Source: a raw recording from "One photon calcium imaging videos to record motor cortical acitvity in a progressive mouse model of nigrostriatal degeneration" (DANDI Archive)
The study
The authors image the primary motor cortex (M1) of freely moving MitoPark mice, which progressively lose nigrostriatal dopamine neurons, and of control mice, repeatedly at several ages during a reach-to-grasp task.

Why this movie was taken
It is one of many recordings in this longitudinal collection, not chosen for its content. It shows MitoPark mouse ncb1940 at the 16-week age point. M1 opposite the dominant paw expresses GCaMP6f from a CaMKII virus (brighter when calcium rises as a neuron fires); the cells are listed as layer 5 corticospinal neurons. The field is seen from the side through a prism lens with a head-mounted one-photon microscope at 20 Hz. Left: fluorescence with out-of-focus glow; any blood vessels look dark. Right: same field, local dF/F minus its 25 px blur, zeroed at each pixel's 25th percentile, shown from -0.3% to +3.7%; active neurons appear as bright spots, but vessel edges can also show with motion or width changes. Field-wide changes are removed on the right. Excerpt of 0 to 59.45 s, 171 frames, each averaging 7 raw frames (about 0.35 s), so fast events are blurred. No motion or bleaching correction; no reach times; scale not recorded; the picture may be rotated or mirrored.

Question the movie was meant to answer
Which M1 neurons are active during the session, when and where, and how does such activity compare across ages and with control mice?

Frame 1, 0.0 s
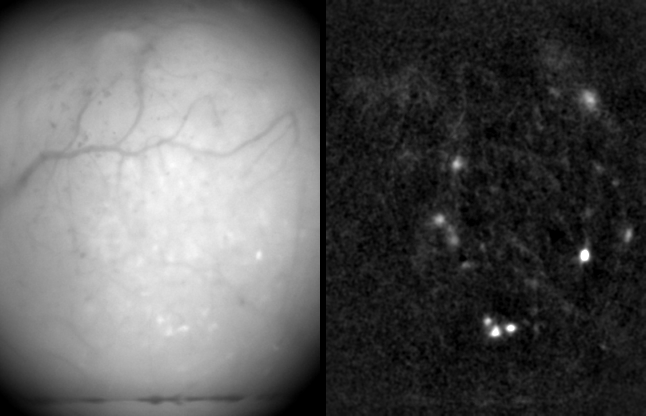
Layer 5 corticospinal neurons carry M1's output to the spinal cord, combining cortical and thalamic input on their dendrites into spike trains that help shape reaching and grasping. Each burst of spikes opens voltage-gated calcium channels, and GCaMP6f brightens as calcium enters, then dims over a few hundred milliseconds or more as calcium is cleared. In MitoPark mice, dopamine neurons fail progressively because they lose the mitochondrial transcription factor Tfam. Cortical output may change through altered basal ganglia–thalamic drive, loss of dopamine input to M1, or both; this recording samples that output at 16 weeks, but one movie cannot isolate the effect of dopamine loss.

Activity is now sparse. A tight cluster of about three cell-sized spots and one isolated neuron are far above their own baselines, while about five weaker, blurrier spots are probably less active or out-of-focus cells. Most of the labelled tissue is quiet, at least relative to its baseline, so these cells are not part of a field-wide discharge, although any shared component would be subtracted. A faint streak rising from the isolated neuron could be its apical dendrite. Haemoglobin darkens a branching vessel that crosses the cortex supplying this tissue. Whether the mouse is reaching is unknown.

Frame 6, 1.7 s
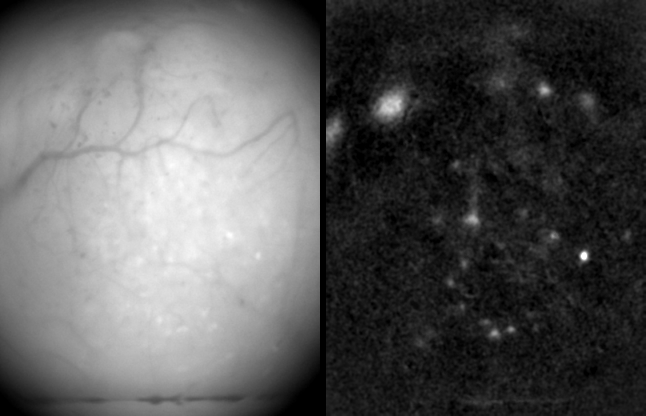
Activity passes from one small set of neurons to another. The lower cluster dims fastest in the first 0.7 s and then more slowly, as expected when firing drops and calcium is pumped out. The weaker cells of the first frame fade too. The isolated neuron looks constant only because the local-change display saturates; its raw fluorescence peaks near 0.35 s and has lost about 40% of that rise by 1.7 s. In pyramidal neurons GCaMP6f loses half its signal in roughly 0.3 s after a brief burst (PMC5138832), so this slow fall suggests firing that tapers rather than stops at once.

From 1.4 s new cells switch on. One soma brightens together with a straight process extending toward the large vessel, most likely its apical dendrite, where backpropagating spikes or dendritic calcium spikes could admit calcium. Two broad patches beyond the vessel also rise; their size suggests out-of-focus cells or dendritic tufts rather than single sharp somata. Vessel edges flicker at 0.7–1.4 s, indicating slight brain motion, so the recruitment may accompany movement, but no behaviour is shown.

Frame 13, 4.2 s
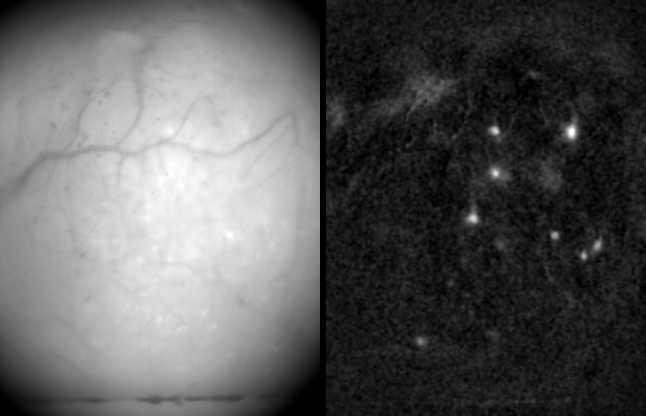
Activity is handed on again: neurons active earlier wind down while others switch on, so at any moment only a few cells carry the output. The isolated neuron continues the slow decline it began in the first second, reaching half its peak near 2.1 s and about a fifth by 4.2 s, as expected if its firing tapers and calcium is cleared; a close neighbour lights up from 2.4 s. The lower cluster has nearly returned to baseline.

By 3.8–4.2 s two compact cells just beyond the large vessel brighten sharply, one after a weak rise from 2.8 s. A third, on the near side, flashes at 2.8 s, fades, then returns more strongly, suggesting two separate bursts. The soma with the presumed apical dendrite stays elevated throughout, too long for one brief burst, so it probably keeps firing.

The brightest broad patch fades as a more diffuse one beside it persists, suggesting separate out-of-focus cells or tufts. Thin vessel-edge lines at 4.2 s hint at slight motion, but the cells' multi-frame rises are more consistent with calcium.

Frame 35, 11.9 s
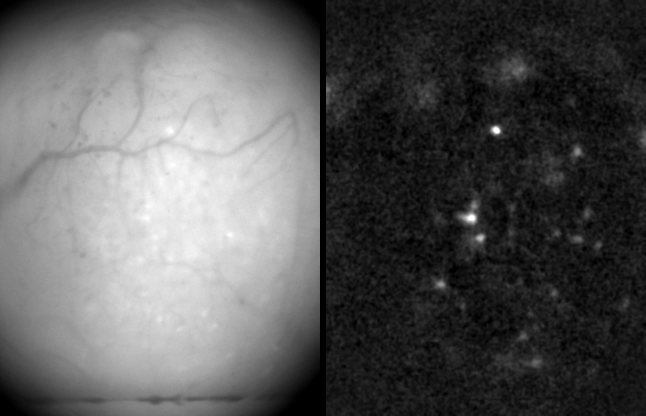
The corticospinal population keeps rotating through small active sets, but some neurons return repeatedly. Of the two cells that lit up beyond the large vessel, one dims by 5.6 s and stays low, while the other fades until about 7–8 s, jumps back by 8.8 s and stays high, with small dips, to 11.9 s. That second rise outlasts one brief burst, so it probably reflects renewed, repeated spiking.

At 8.0 s three well-separated near-side neurons switch on within one frame (0.35 s), while the tissue is still, and fade in step by 9.1 s, suggesting shared input.

The soma with the presumed apical dendrite is elevated throughout, strongest near 7–8.8 and 11.9 s. A spot just above it appears by 8.0 s, is lost at 9.4 s and outshines it at 10.5 s. Such independence favours a second neuron. At 8.0 s its thin process follows a different line from the one seen over the lower soma earlier, so each cell probably has its own dendrite.

Broad glows beyond the vessel come and go, consistent with out-of-focus cells or tufts. Vessel edges show near 5.6–6.6 and 10.5–10.8 s, so slight motion could alter faint signals, though hardly the strongest cells' re-firing.

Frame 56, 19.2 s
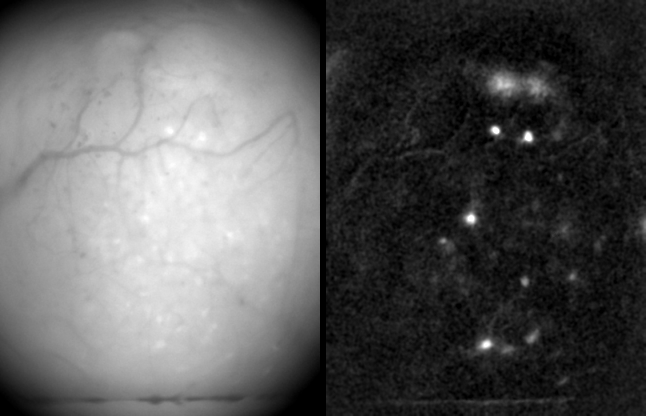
The corticospinal population passes through a relative lull near 15.4 s and then builds a new active set from both returning and newly recruited neurons. The persistent cell beyond the large vessel declines from 11.9 s to a trough near 15.7 s, then climbs back by 16.8 s and is near its maximum at 18.2–19.2 s, suggesting renewed firing. A compact neighbour, a different cell from its partner at 4.2 s, is weak at 18.2 s and bright from 18.5 s; this later onset argues against one shared burst. A deeper cell flares at 13.3 s and has lost over half its signal by 14.3 s, consistent with brief spiking and calcium clearance; a different cell nearby is bright at 19.2 s.

The neuron above the repeatedly active soma rivals it at 13.3–14.3 s, then fades while the lower cell recovers. At 13.3 s a thin process extends from the upper neuron. It leans away from the straighter line seen when the lower soma fired alone, and no vessel runs along it, so the two neurons probably each have an apical dendrite.

Two broad glows at 19.2 s could be tufts or out-of-focus cells. Vessel-edge lines mark motion, but the compact cells' independent time courses favour calcium.

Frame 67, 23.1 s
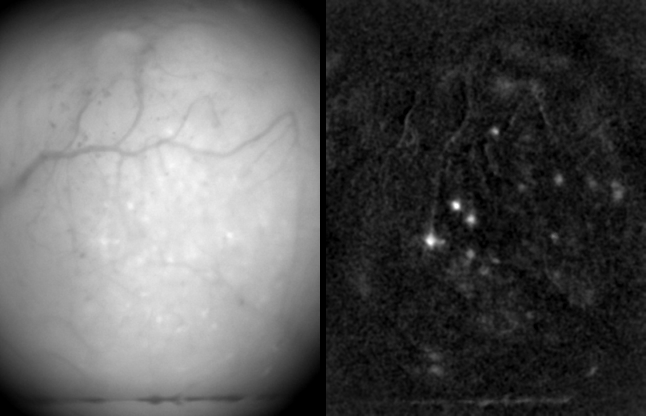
The corticospinal population hands activity on again, through overlapping bouts of different length rather than one shared burst. The recurring lower soma is already strong at 19.2 s; a third neuron close to it, not its earlier upper partner, which now stays quiet, is faint at 19.9 s, bright by 20.6 s and strongest near 21.0–21.7 s. Both decline only partly by 23.1 s, so they probably keep firing for a while. At 20.6 s a thin process rises from this new neighbour, but a vessel branch runs beside it, so a dendrite is uncertain.

Deeper cells are briefer: the group active at 19.2 s fades as another lights up, peaks near 21.0 s and is weak by 22.4 s. Beyond the large vessel, one compact cell fades by about 20.6 s, its partner more slowly. At 22.8 s the three neurons that fired in step at 8.0 s brighten together again. By 23.1 s a new neuron beside the pair has brightened within 0.7 s, with a possible apical dendrite, although a vessel edge runs close by.

Vessel outlines change from the main trunk to its branches, suggesting the brain's displacement changed direction, perhaps with movement.

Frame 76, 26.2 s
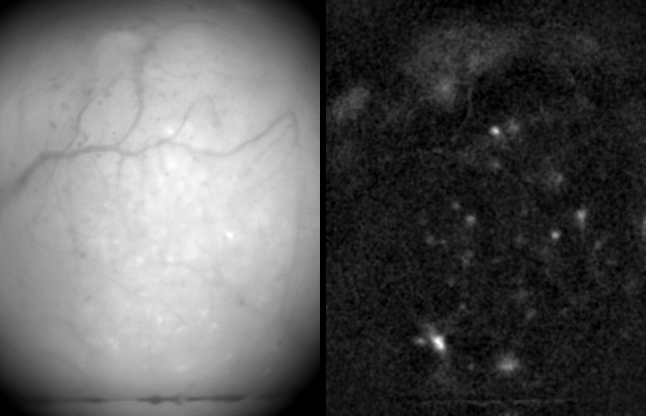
The corticospinal population moves its activity from the cells around the recurring soma and its new neighbour to a group much farther from the large vessel. The neuron beside this pair stays strong at 23.8 s, then fades to about a quarter of its peak by 25.9 s. Its process dims with the soma by 24.1 s even as vessel-branch outlines return, modestly favouring dendritic calcium over a vessel edge. A cell below the pair, one of the three that brightened together at 22.8 s, peaks at 24.1 s and is weak by 25.2 s, suggesting a brief burst; its two companions rise only slightly with it. The pair itself declines more slowly, its upper member losing most.

Far from the vessel, separate neurons begin to rise by 25.2 s. One peaks near 25.5–25.9 s, while an elongated signal, perhaps two adjoining cells, becomes dominant by 26.2 s. Beyond the vessel, the persistent cell stays low from 24.5 to 25.9 s and revives at 26.2 s; a weak neighbour, different from its partner at 19.2 s, is visible from 25.2 s.

Broad glows spread beyond the vessel at 25.9–26.2 s, possibly tufts or out-of-focus cells. Vessel outlines have weakened, so motion alone is an unlikely cause of the new bright somata.

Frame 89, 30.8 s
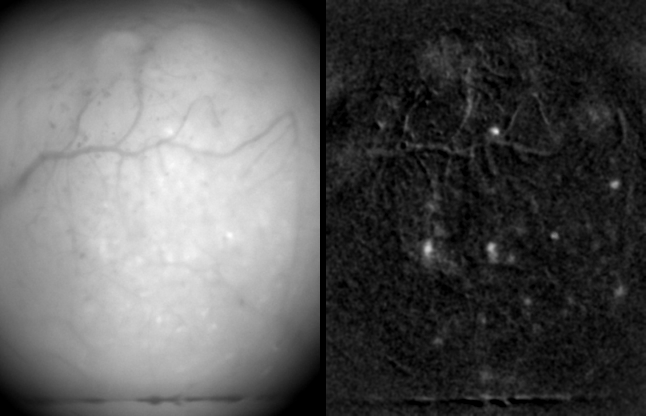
The corticospinal population moves its activity away from the group far from the large vessel while one neuron beyond the vessel enters a prolonged bout. The elongated far signal peaks at 26.6–26.9 s and is weak by 28.7 s, as expected if firing slackens and calcium is cleared. The persistent cell dips at 26.9 s, is strong again by 28.0 s, holds that level to about 29.8 s and is only partly down by 30.8 s, so it probably spikes repeatedly. The weaker neighbour that appeared at 25.2 s fades by 28.7 s, arguing against a shared drive that locks the two together.

Briefer cells come and go around it: one on the near side of the vessel rises, peaks at 27.3–27.6 s and is almost gone by 28.7 s, and a mid-field trio is strongest at 29.4–29.8 s.

From 29.8 s the vessel outlines return, and by 30.8 s they mark most branches, indicating larger brain displacement, perhaps with movement. Two spots that appear by 30.4 s, as the outlines strengthen, could be newly firing neurons or shifted bright tissue; another cell, already visible at 30.1 s, is more convincingly active.

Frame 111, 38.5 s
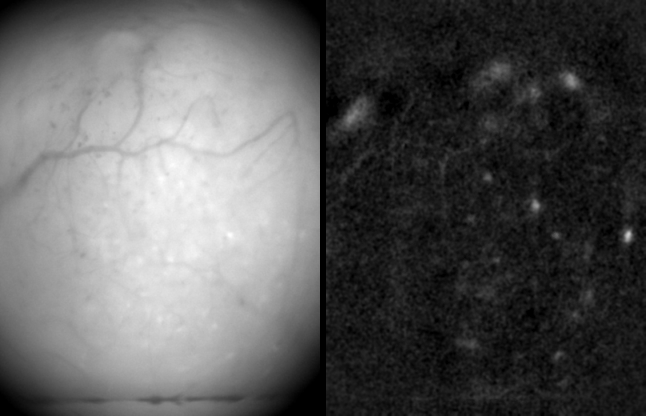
The corticospinal population keeps a broad, shifting set active to about 33.6 s, then thins to two or three cells by 38.5 s as the brain settles. By 32.2–33.2 s, roughly ten compact neurons are above baseline, no more than in several earlier sets, while the persistent cell beyond the vessel fades and is lost by 34.6 s, consistent with the end of its long bout. The two spots that appeared near 30.4 s outlast the 30.8 s frame, and the left one dims while vessel outlines stay strong, so calcium is the likelier cause.

Bout lengths differ again. The recurring near-side soma is active again from 32.2 to about 37 s, strongest at 33.6–33.9 s, probably through repeated spiking; another neuron flares at 33.2–33.6 s and is weak by 34.6 s. Two cells far from the vessel are bright at 36.0 s, and other cells are prominent at 38.5 s.

Vessel outlines peak at 34.6–35.0 s and nearly vanish by 37.1 s, so some of this recruitment may accompany movement. The brightest spot at 34.6 s was already strong at 33.9 s, before that displacement, so it is probably a firing neuron. Broad glows beyond the vessel then rise as outlines fade, suggesting out-of-focus cells or tufts; the elongated edge glow is less certain.

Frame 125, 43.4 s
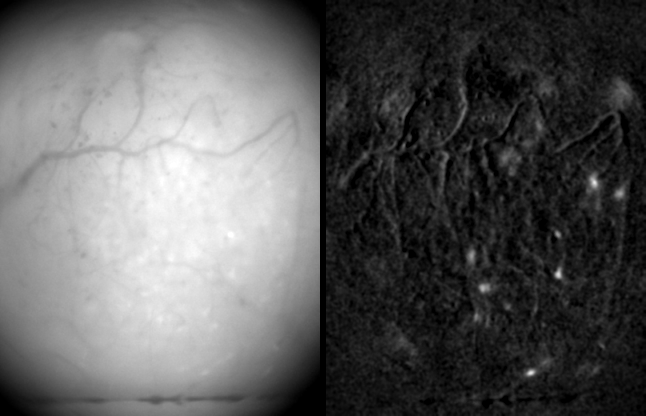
The corticospinal population cycles through active sets, and three neurons that fire together return together about four seconds later. At 39.2 s, two near-side neurons and one with a thin process, probably its apical dendrite, brighten. All are lost or much weaker by 40.2 s, as expected after brief spiking and calcium clearance. One revives by 42.3 s, the others by 43.0 s, and all three are elevated in the same positions at 43.4 s. These are the neurons that brightened together at 8.0 and 22.8 s. Four shared episodes are more than independent bouts of these lengths would be expected to give, so shared input or a recurring ensemble is likely.

Between these episodes, a previously weak cell stays bright from 40.2 to 41.6 s, probably by firing repeatedly. A signal beside the large vessel flares at 41.6 s and is much weaker by 42.7 s. Far from the vessel, one neuron is strong at 40.9–41.6 s, then activity shifts to an adjoining site, so two neighbouring cells are likely.

Strong vessel outlines return only at 43.4 s, suggesting brain displacement, perhaps with movement; the trio's appearances at 8.0 and 39.2 s in nearly still tissue favour calcium.

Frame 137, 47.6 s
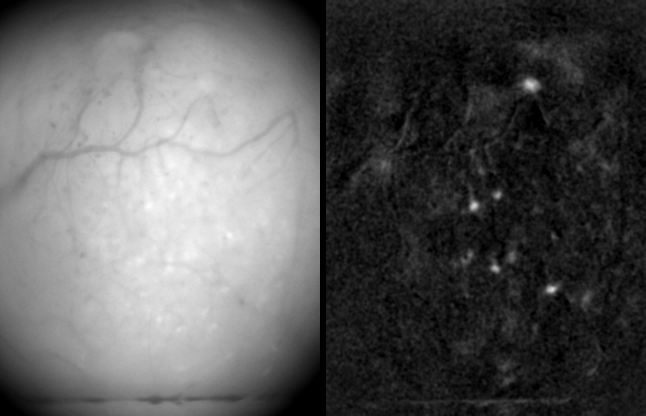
The corticospinal population hands activity from mid-field to neurons nearer the large vessel as brain motion subsides. The trio that returned at 43.4 s fades together by 44.8 s, consistent with another brief bout under shared input, the fourth seen in this recording. Vessel outlines peak near 43.8 s and are almost gone by 44.8 s, when a compact mid-field group is brightest; with the tissue steadier, its signal is more convincingly calcium. By 45.5 s its strongest member has dimmed while adjacent cells have joined, so the cluster is recruited in staggered order.

From 45.8 s two near-side neurons switch on in successive frames. One stays strong through 46.9 s, probably by repeated spiking, then dims as the upper neuron of the recurring soma's pair brightens at 47.6 s. Two cells farther from the vessel, in mid-field, brighten near 47.2 s; the deeper one is still bright at 47.6 s.

Beyond the vessel, broad glows fade after 44.8 s and another appears by 46.2 s. The strong spot at 47.6 s lies elsewhere and is wider than most somata, probably a slightly defocused cell; outlines nearby are faint, so motion alone is unlikely.

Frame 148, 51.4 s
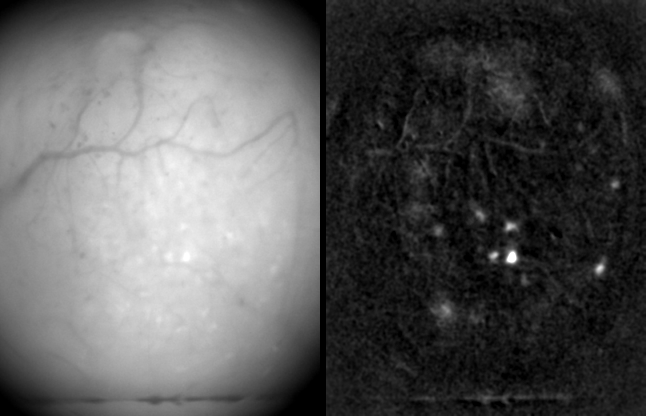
The corticospinal population shifts its strongest activity to two adjacent mid-field neurons whose bouts overlap but whose lead changes. Both rise at 48.3 s, the right one more strongly; it stays visible at 49.0 s when vessel outlines almost vanish, then dims. The left one leads by 50.0 s, both are strong at 50.7 s, and by 51.4 s the right one dominates, standing out even in the raw fluorescence, while its partner fades. This suggests partly shared inputs but separate spike trains, with the right cell's second rise probably reflecting renewed bursting.

Around them, bouts are shorter. The upper neuron above the recurring soma peaks near 48.0–48.3 s and has halved by 49.7 s, when another to its left is already bright; that one then declines from 50.0 s. A neuron farther to the right is bright by 50.7 s with a thin process, possibly its apical dendrite, and another cell joins just above the pair by 51.1–51.4 s.

Beyond the vessel, the compact signal fades after 48.3 s into broader glows, possibly tufts or out-of-focus cells. Vessel outlines return from 49.7 s, so movement may accompany this recruitment.

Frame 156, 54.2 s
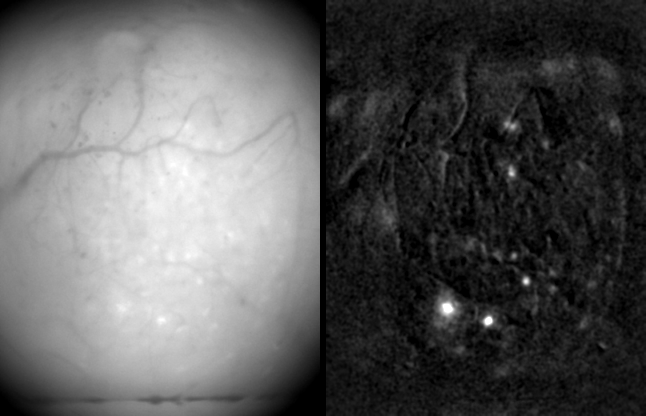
The corticospinal population passes its strongest activity from the mid-field pair to deeper neurons, through an intermediate neighbour. That neighbour, barely visible below the right pair member at 51.4 s, is bright by 51.8 s and leads by 52.5 s. The right member holds most of its signal to 53.2 s and falls to about a third of its peak by 54.2 s; the neighbour falls faster from its higher peak to about half. This is slow for calcium clearance after one burst, so firing probably tapers rather than stops abruptly.

Meanwhile a deeper, haloed signal builds from 51.4 s to its strongest near 53.9–54.2 s. Its compact core suggests one neuron firing repeatedly, with scattered light or defocused neighbours around it. A second deep cell, a member of the cluster that was active at 0 s, is bright by 53.9 s, and both now stand out in raw fluorescence.

Around the large vessel, recruitment is staggered: one cell just beyond it is bright by 52.1 s, a near-side cell by 53.2 s, and another signal beside a vessel branch by 53.9 s. Outlines surge at 52.5 s and return at 54.2 s, but the tissue is quieter between, so these rises are more likely calcium than displacement.

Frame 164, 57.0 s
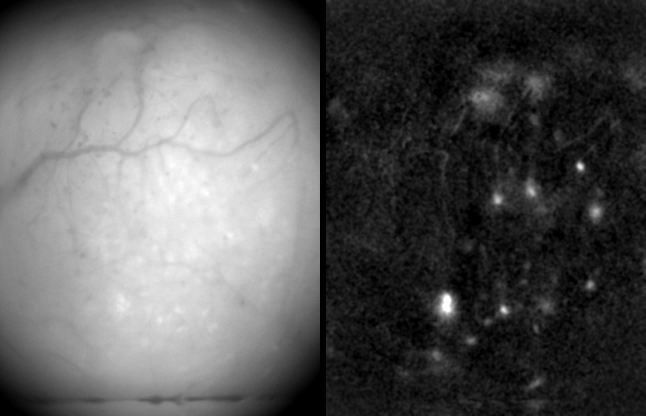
The corticospinal population keeps its deep focus going while a new set switches on nearer the large vessel. The haloed deep signal stays strong throughout, but it lengthens toward the vessel and by 57.0 s has two bright lobes. A close neighbour has therefore probably joined in, so the "one neuron" I inferred earlier is better read as at least two cells, the first likely still spiking repeatedly. The second deep cell dims in steps and is weak by 56.0 s, consistent with firing that tapers off.

Another neuron, off to the right, is bright by 55.6 s and already fading by 56.7 s, a short bout. The cells beside the vessel and its branch have largely faded by 55.3 s. Then, by 56.7 s, four near-side signals emerge, and two of them sharpen further by 57.0 s. Vessel outlines fade meanwhile, which favours calcium over displacement.

Beyond the vessel, broad glows grow from 56.0 s, probably tufts or out-of-focus cells joining around the same time.

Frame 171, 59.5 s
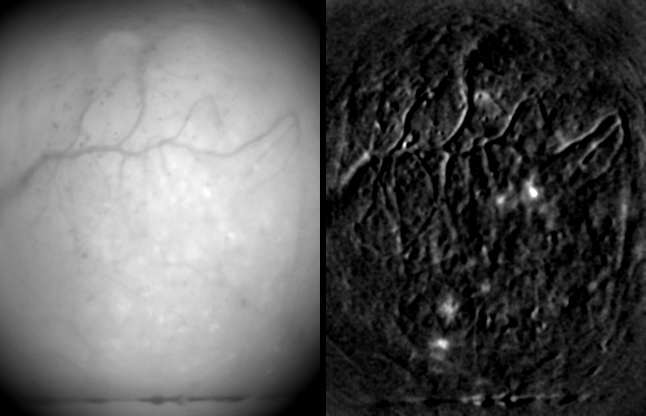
The corticospinal population narrows its output near the large vessel to one sustained neuron, while deep activity passes to neighbours still farther from the vessel, all of which have fired before. Of the four near-side cells, one strengthens by 57.4–57.7 s and stays bright to the end, standing out in raw fluorescence too, so it probably spikes repeatedly. Its left companion persists more weakly, while the two to the right fade in steps, the broader one first.

The two-lobed deep signal dims from 57.7 s, as expected if firing tapers and calcium is cleared. Just below it, two adjacent spots rise from 57.4 s and peak near 58.1 s; they lie where the deep group fired near 21.0 s. By 58.8 s a third appears between them and the fading lobes, at the site of the elongated signal of 26.2 s, and it leads at 59.5 s. So this deep patch contains neurons that return, again in staggered order.

Beyond the vessel, one glow gains a compact core by 57.7 s, so it probably includes a slightly defocused soma. Vessel outlines show moderately at 58.4 s and surge at 59.1–59.5 s, implying brain displacement, perhaps with movement. The earlier rises precede the surge, but the apparent loss of faint cells at the end is uncertain.

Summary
Layer 5 corticospinal neurons turn cortical and thalamic input into spike trains for the spinal cord; GCaMP6f brightens as those spikes admit calcium. Over 59.5 s this population worked through small, changing active sets, with most labelled tissue near its own baseline. A deep cluster and an isolated neuron led at 0 s. Two compact cells beyond the large vessel rose at 3.8–4.2 s; one returned repeatedly, with strong bouts near 9–14, 17–21 and 28–30 s, and was lost by 34.6 s. By one brightness cut-off, about two to a dozen compact cells were active at once, fewest near 38.5 s and most near 24–25 and 57–58 s. Three separated neurons were active together at 8.0, 22.8, 39.2 and 43.4 s. Two adjacent mid-field cells then exchanged the lead (48.3–51.4 s), before activity moved through a neighbour to deeper cells (52.5–54.2 s). The movie ended with one sustained near-side neuron and deep cells that had fired earlier (near 21 and 26 s). Some bouts lasted under about 1.5 s, others several seconds, probably through repeated spiking. Vessel outlines surged at intervals, most strongly at 59.5 s, implying brain displacement, perhaps with movement.

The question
The movie answers this partly. It shows which compact cells brighten, when and where: the deep cluster and isolated neuron at 0 s, two cells beyond the vessel at 19.2 s, the mid-field pair at 51.4 s, and the near-side neuron at 59.5 s. Activity is sparse, staggered and spread across the field. Broad glows cannot be assigned to single cells, and faint signals are unreliable near 30.8, 35.0, 43.8 and 59.5 s, when vessel edges are strong. The brightest cells saturate the local-change display, so their decline shows later there than in raw fluorescence. Spikes are not resolved, and any field-wide component is removed. Without reach times, no cell can be linked to reaching. With one mouse at one age, the movie says nothing about change with age, difference from controls or dopamine loss.

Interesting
1. Adjacent neurons exchange the lead. The mid-field pair rises together at 48.3 s but changes leader at 50.0–51.4 s, and the same two cells fired apart earlier (29.4–29.8 and 31.1–31.5 s). Deep neighbours are recruited in steps at 57.4–59.5 s. Local inhibition or staggered input could separate their firing. The timing is fairly clear; the mechanism is a guess. Motion-corrected traces tested against time-shuffled data, then silencing of interneurons, would test it.

2. Three well-separated neurons are active together four times, at 8.0, 22.8, 39.2 and 43.4 s, twice while the tissue was nearly still (8.0 and 39.2 s). Shifting their traces in time rarely reproduces this, so they probably share input or belong to a recurring ensemble. Confidence is moderate, because the trio was picked by eye and only one minute is shown. Counting their coactivity across whole sessions and aligning it to limb video would test this.

3. Broad glows beyond the vessel recur, often independently of nearby compact cells (19.2 s, 56.0–57.7 s). They could be apical tufts receiving their own input, or defocused somata; one gained a compact core by 57.7 s. Recurrence is clear, identity uncertain. Two-photon imaging with sparse labelling, and correlation with somata below, would distinguish these.

